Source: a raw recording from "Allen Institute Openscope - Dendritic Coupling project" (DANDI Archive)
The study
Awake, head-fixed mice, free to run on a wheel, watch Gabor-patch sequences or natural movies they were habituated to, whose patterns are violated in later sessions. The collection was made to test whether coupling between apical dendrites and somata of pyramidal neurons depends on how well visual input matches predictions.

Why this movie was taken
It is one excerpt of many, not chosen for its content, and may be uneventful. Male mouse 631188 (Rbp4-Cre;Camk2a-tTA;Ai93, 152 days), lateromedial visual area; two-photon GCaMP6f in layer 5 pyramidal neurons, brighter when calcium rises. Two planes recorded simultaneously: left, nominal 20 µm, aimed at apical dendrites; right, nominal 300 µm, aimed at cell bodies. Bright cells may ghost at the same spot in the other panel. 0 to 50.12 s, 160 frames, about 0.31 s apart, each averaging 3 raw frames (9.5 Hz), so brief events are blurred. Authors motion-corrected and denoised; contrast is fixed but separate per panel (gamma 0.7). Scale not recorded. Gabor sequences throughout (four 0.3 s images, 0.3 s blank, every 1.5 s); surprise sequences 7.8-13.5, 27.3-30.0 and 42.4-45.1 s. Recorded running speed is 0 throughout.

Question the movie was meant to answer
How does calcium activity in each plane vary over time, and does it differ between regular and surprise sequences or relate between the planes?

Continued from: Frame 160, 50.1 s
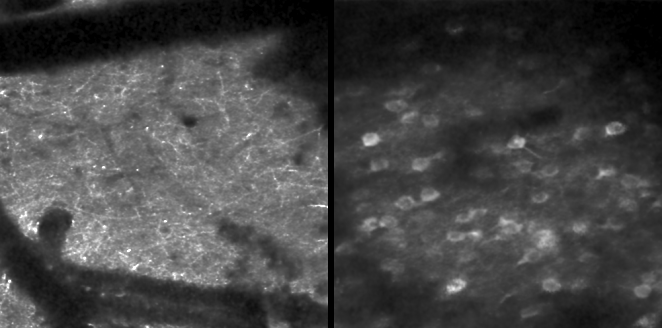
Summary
Layer 5 pyramidal neurons combine input to their cell bodies with feedback reaching apical tufts in layer 1. GCaMP6f reports the resulting calcium: somatic transients mostly follow spike bursts, while tuft signals can come from local dendritic spikes or back-propagation. For the first 20 s, a few somata brightened singly, including one strong transient at 11.7 s. From about 20 s, bursts became more frequent, from about 0.1 to about 4 active sites per view, and passed among neurons at 20-22, 27, 33-35, 38.5, 41.6-43.5 and 45-50 s. Most somata returned to rings within about a second; the outermost one often took longer, probably through longer firing. Layer 1 showed brief branch flashes and, from 27 s, diffuse rises across most of the field: about 8% at 27.1 s and 10-13% at 41.6-42.9, 44.8, 46.0 and 49.2 s. Persistent puncta kept their contrast during the rises checked, so these are probably calcium in many unresolved processes, not a change of gain or focus. Slow focus change may still contribute to the fading of one thin somatic process by 47 s and its return at 49 s.

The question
The movie answers this partly. Activity varies in both planes: somata fire in staggered, sparse bursts, while layer 1 combines branch flashes with diffuse rises. No consistent difference between regular and surprise sequences is visible. The first block (7.8-13.5 s) was as sparse as the regular sequences before it. The other two were busier on average, but their bursts began beforehand (26.8-27.1, 41.3-41.9 s), and activity stayed high in the regular sequences after 45.1 s. The planes are clearly related as populations: their field-wide signals rise and fall together (correlation about 0.85), too strongly for the small ghosts to explain. The same holds in a session of this mouse without violations, so it does not need surprise. For single neurons, coupling is only suggested: left-side branches follow the tapered soma beneath them at 41.9, 42.9 and 45.1-45.4 s, only weakly at 49.5 s, and a left-side process peaks with the soma beneath it at 43.8 s. Three surprise blocks, blurring, ghosts and untraced tufts leave the rest unanswered.

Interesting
1. Certain neurons repeatedly fire together. The tapered soma and the ringed cell below it pair at 27.4 and 49.2-49.5 s; the upper-left and outermost somata pair at 38.5 and 43.5 s, though each also fires alone. The elongated central cell fires at 41.9 and 46.3 s with different partners. They may form loose ensembles sharing input. Confidence is low, with two coincidences each. Correlations across the session against shuffled traces, then targeted photostimulation, would test this.

2. Individual layer 1 branches may act separately. One arm of a forked dendrite flares at 41.3 s, both peak at 42.9 s, and the signal is left mainly in one by 43.5 s. In primary visual cortex, tuft transients of layer 5 cells were mostly global and branch-specific events rare, while about 40% of somatic events faded before the tuft (PMC6974354). Confidence is moderate that the signals are dendritic, low about mechanism. Sparse labelling with faster imaging of tuft, trunk and soma would help.

3. Firing becomes denser after about 20 s without running. Arousal could shift while the mouse is still, although visual drive or chance could also explain it. Confidence is high for the increase, low for its cause. Pupil and face tracking, compared with population rates across the session, would test it.

